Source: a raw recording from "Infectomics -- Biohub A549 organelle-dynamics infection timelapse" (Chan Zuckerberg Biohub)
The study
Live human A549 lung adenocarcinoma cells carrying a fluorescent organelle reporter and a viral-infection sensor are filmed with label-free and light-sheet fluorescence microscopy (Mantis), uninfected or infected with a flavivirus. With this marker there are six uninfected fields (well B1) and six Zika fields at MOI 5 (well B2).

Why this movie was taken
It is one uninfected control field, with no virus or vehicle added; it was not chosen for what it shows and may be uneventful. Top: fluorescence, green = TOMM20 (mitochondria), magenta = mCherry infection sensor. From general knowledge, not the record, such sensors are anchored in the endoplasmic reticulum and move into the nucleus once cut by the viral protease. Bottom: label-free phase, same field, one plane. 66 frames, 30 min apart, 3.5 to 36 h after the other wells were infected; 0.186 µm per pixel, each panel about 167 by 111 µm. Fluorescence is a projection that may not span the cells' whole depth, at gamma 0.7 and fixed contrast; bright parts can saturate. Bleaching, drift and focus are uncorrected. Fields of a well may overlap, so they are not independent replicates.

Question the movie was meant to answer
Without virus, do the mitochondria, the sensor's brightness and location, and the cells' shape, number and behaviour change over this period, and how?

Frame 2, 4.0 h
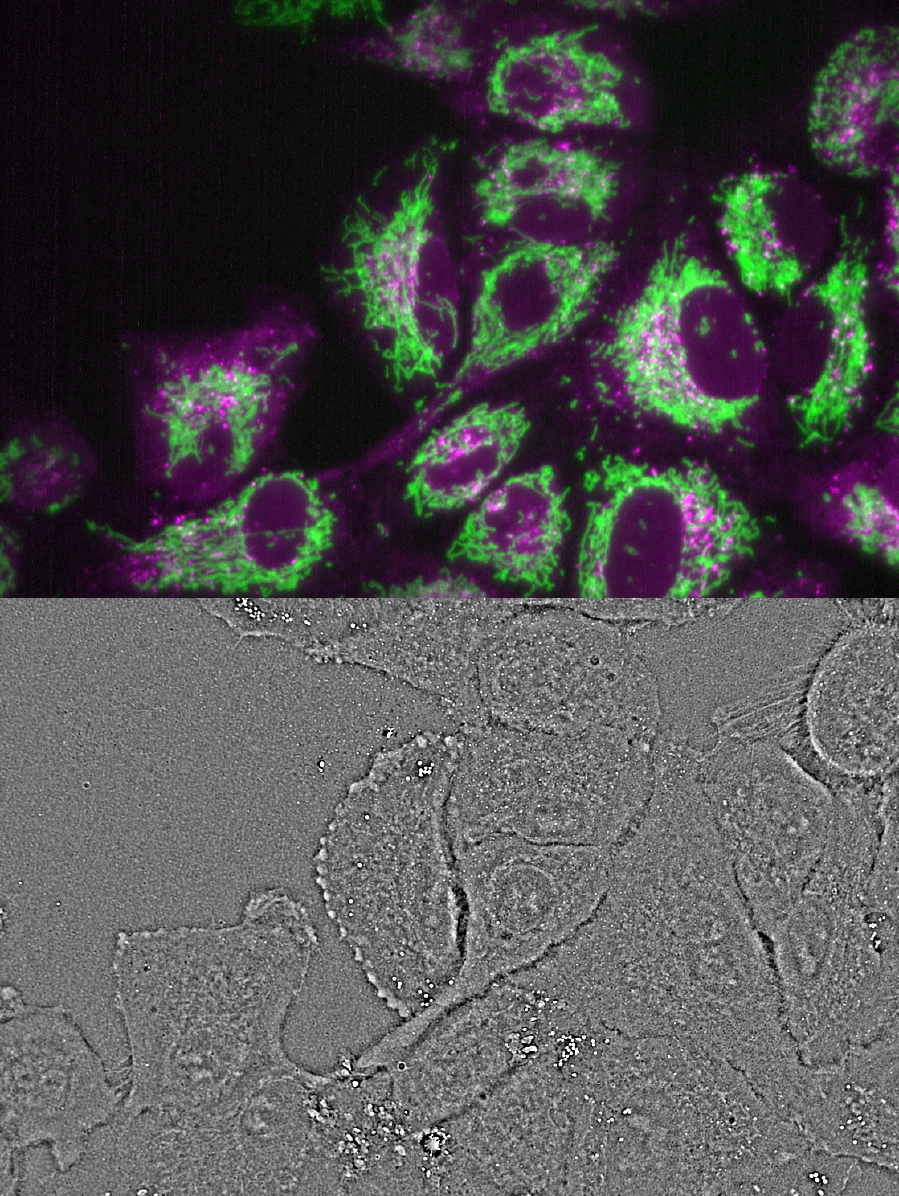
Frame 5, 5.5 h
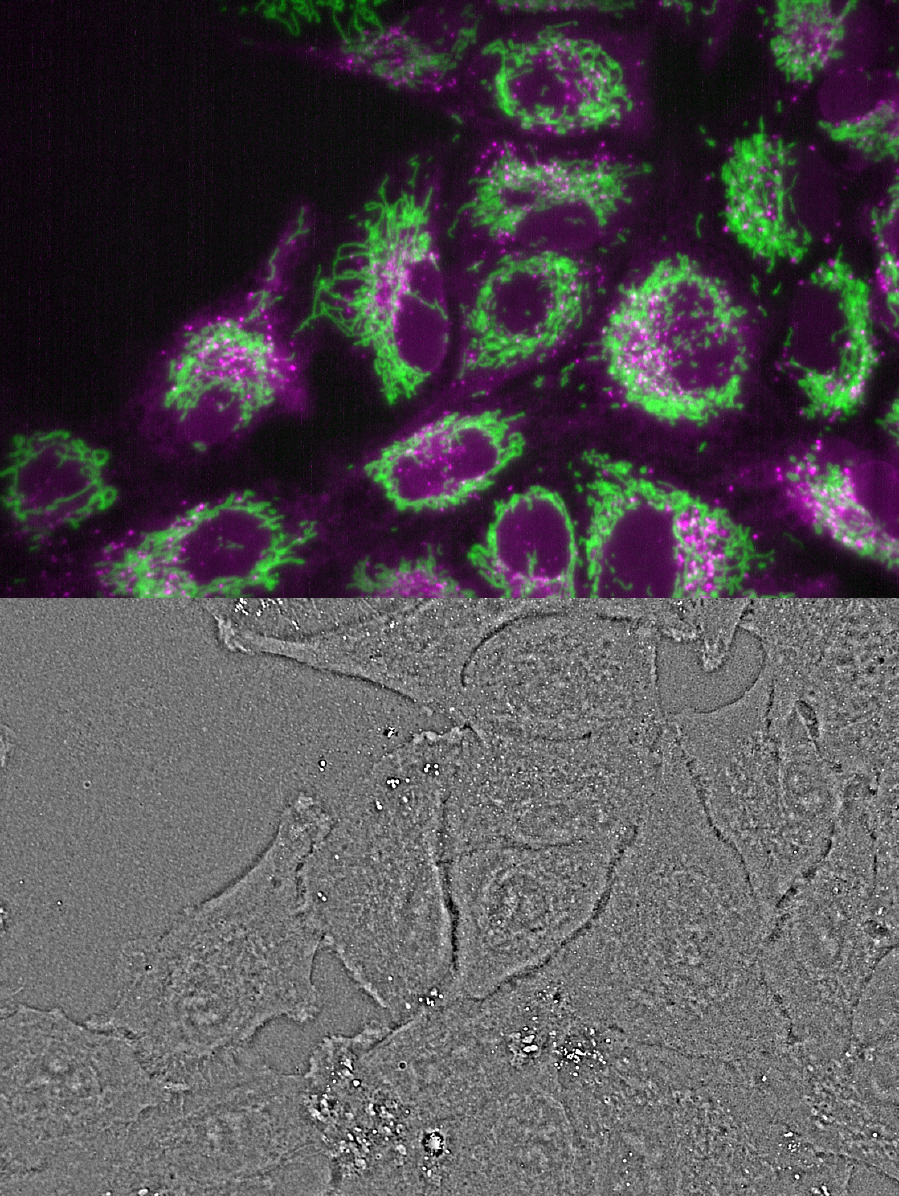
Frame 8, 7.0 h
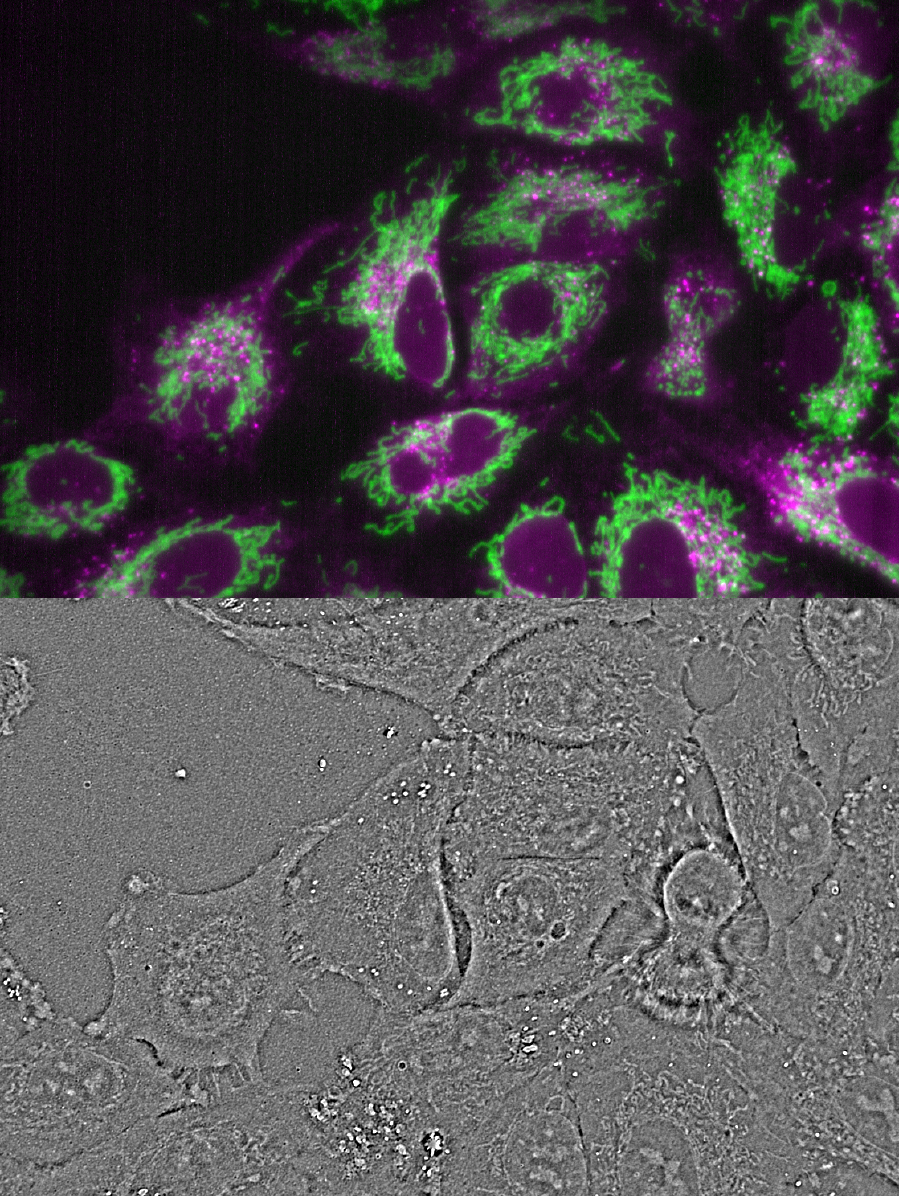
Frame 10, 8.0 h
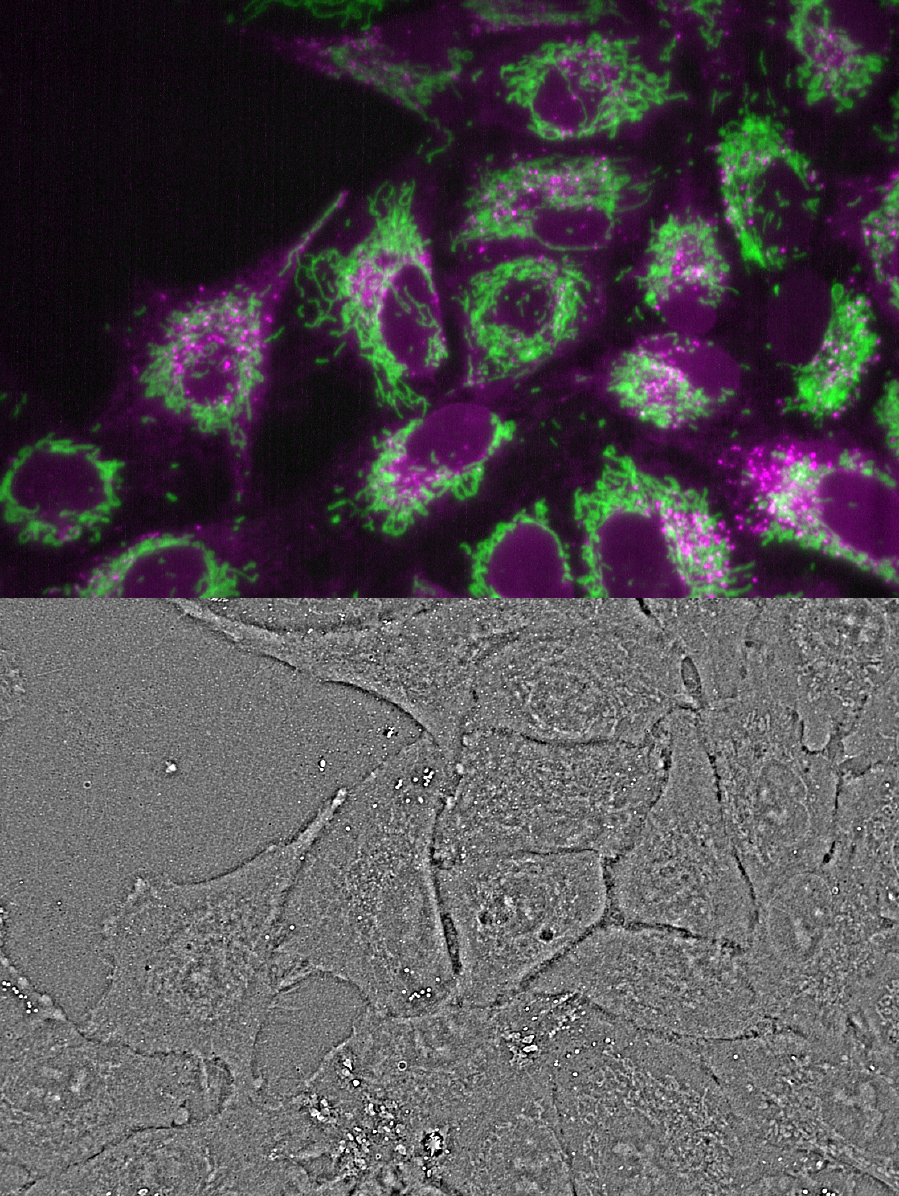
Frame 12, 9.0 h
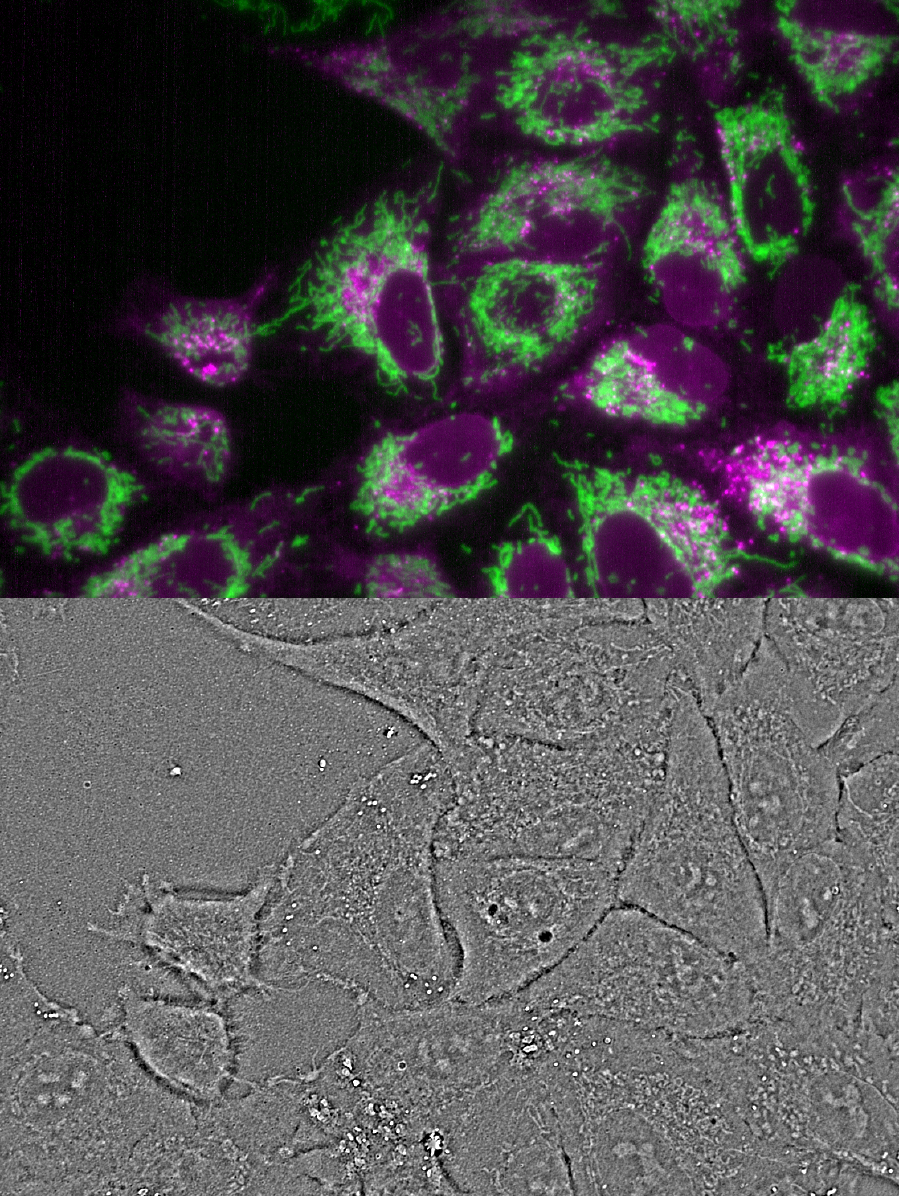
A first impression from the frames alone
One daughter can apparently be followed from birth to its own mitosis: a cell cycle of about 31 h. Following position and neighbours, the upper-left daughter of the 4.0 h division drifts slowly left, keeps a perinuclear mitochondrial ring, and seems to be the cell that rounds at 35.0 h and is two cells by 35.5 h. The notes list both divisions but do not link them. A549 populations are usually quoted as doubling in roughly a day, so this cycle looks slow, perhaps from crowding, light dose or the reporters. It also weakens the summary's idea that the small central sisters are specially delayed: they had only about 25 h. Both daughters of the 7.0 h division and the upper 10.5 h pair also seem undivided at 36.0 h.

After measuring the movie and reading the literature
Slow cell cycles in filmed, uninfected lung cells
One uninfected lung cancer cell was followed without a break from its birth to its own division about 31.5 hours later, and none of the 17 other newborn cells that could be followed for 24 hours or more divided again, so this one cell is not unusual among those that could be tracked; why they are slow was not tested.

First, what is missing: no low-light or phase-only control, no growth curve and no second well, so the cause cannot be tested. About half the daughters born on film could not be followed.

The first reader's link is correct. The sphere beside the debris at 3.5 h is two cells at 4.0 h. Its upper-left daughter stays one continuous cell through nearly every frame, drifts 34 µm left, is spread at 34.5 h, rounds at 35.0 h and is two cells at 35.5 h. The cycle is 31.5 h, within about half an hour. Its sister left the field.

Is this one slow cell? In the uninfected fields, 17 other daughters were followed for 24-31.5 h and 0 divided again. Eleven are firm, seven here and four in field 001001; six rest on smaller pictures. Published A549 cells cycle in 20.1 h, SD 4.2 h (PMC4964947), so about 16 of 17 should have divided. Even the firm set, one daughter per mother, makes a 24 h mean unlikely (5e-5); 28 h is doubtful (0.011) and 32 h fits (0.12). The focal cell is slow against the literature but ordinary among tracked neighbours, and the small central sisters (at least 25 h) are not shown to be specially delayed. The limit on this: with seven firm families up to 35% could still divide by 24 h, and the lost daughters could be faster.

Cause is inference. The mCherry sensor alone is unlikely: four sensor-negative daughters of two divisions waited at least 30 h. Mitochondrial pieces shorten by 31-47% in five of five fields, more than artificial blur or dimming gave, which suits a culture or imaging effect without proving one. Mitoses seemed to fall from 30 to 14 between halves, but ambiguous cases move p from 0.01 to 0.15, so I do not rely on this. Light delays mitosis in CHO cells (PMC12738901).

Could the data form produce it? The projection may hide depth, but a missed division would leave two cells where one was seen, and 30-min sampling shows newborn pairs for hours. Tracking does not depend on brightness. The 32.5 h film cannot show longer cycles, and all fields share one well. The mitochondrial length is from a projection and could change with cell height or focus.

The finding is real and modest, useful mainly as a caution about the uninfected baseline.

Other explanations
1. Identity swap: about 3%; excluded by near-complete frame viewing and tracking.
2. One slow cell in a normal 20-24 h population: about 8%. Against: 0 of 17 others divided at 24-31.5 h. For: about half the filmed daughters were not followed, and sessile cells are easier to keep.
3. mCherry sensor as sole cause: about 5%; 4 of 4 sensor-negative daughters (2 divisions, one clone-like patch) undivided for 30-31.5 h. TOMM20 tag as sole cause: untested, about 10%.
4. Intrinsically slow subclone or passage: about 15%; no growth curve.
5. Light or medium ageing: for, mitochondria shorten in 5 of 5 fields; against or unsettled, fewer late mitoses is sensitive to ambiguous calls (p 0.01-0.15), and shortening can have other causes including density.
6. Crowding: for, the gap closes; against, the focal cell was born beside open space.
Required tests that cannot be run: phase-only or low-light control, seeding density, growth curve, another well.

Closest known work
Nearest: PMC4964947 (opened in passages): A549 bright-field films up to 48 h, mean intermitotic time 21.1 ± 1.2 h, direct tracking 20.1 h, SD 4.2 h, mitoses rising exponentially. Same: line and birth-to-mitosis measure. Differs: no fluorescence or reporters, much faster. Left as new: only that reporter A549 in this uninfected well are slower.
PMC6039982 (opened in passages): A549 pedigrees, control doubling 19 h over 26 h of phase imaging; vehicle present.
PMC12738901 (opened in passages): dose-dependent mitotic delay by light in CHO cells; another line, mainly mitotic entry.
PMC10620154 (abstract only): illumination prolongs mitosis in human cells; not whole cycles.
PMC6299096 (abstract only): heterogeneous intermitotic times in a colon cancer line; a known kind of variation.

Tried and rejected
Phase-ring mitosis detection: too many false hits from borders and debris. Several template tracks lost or jumped (correlation down to 0.07) and were not used unless the all-frame sheets showed the cell. Field overlap: no consistent offset across frames 1, 31, 61; not validated on a known overlap. Closer strips for nine tracks, including the six weaker ones, returned no pictures, so those remain weaker. A check was a syntax error. Pairs in 000001 and 001000 already separate at 3.5 h that divide later have unfilmed births, and some divide well before 36 h (about frames 19, 24, 31, 39, 45, 51, 53, 64); they give no cycle length and cannot exclude cycles under 31 h. Zika fields not opened: they do not bear on uninfected cycle length.

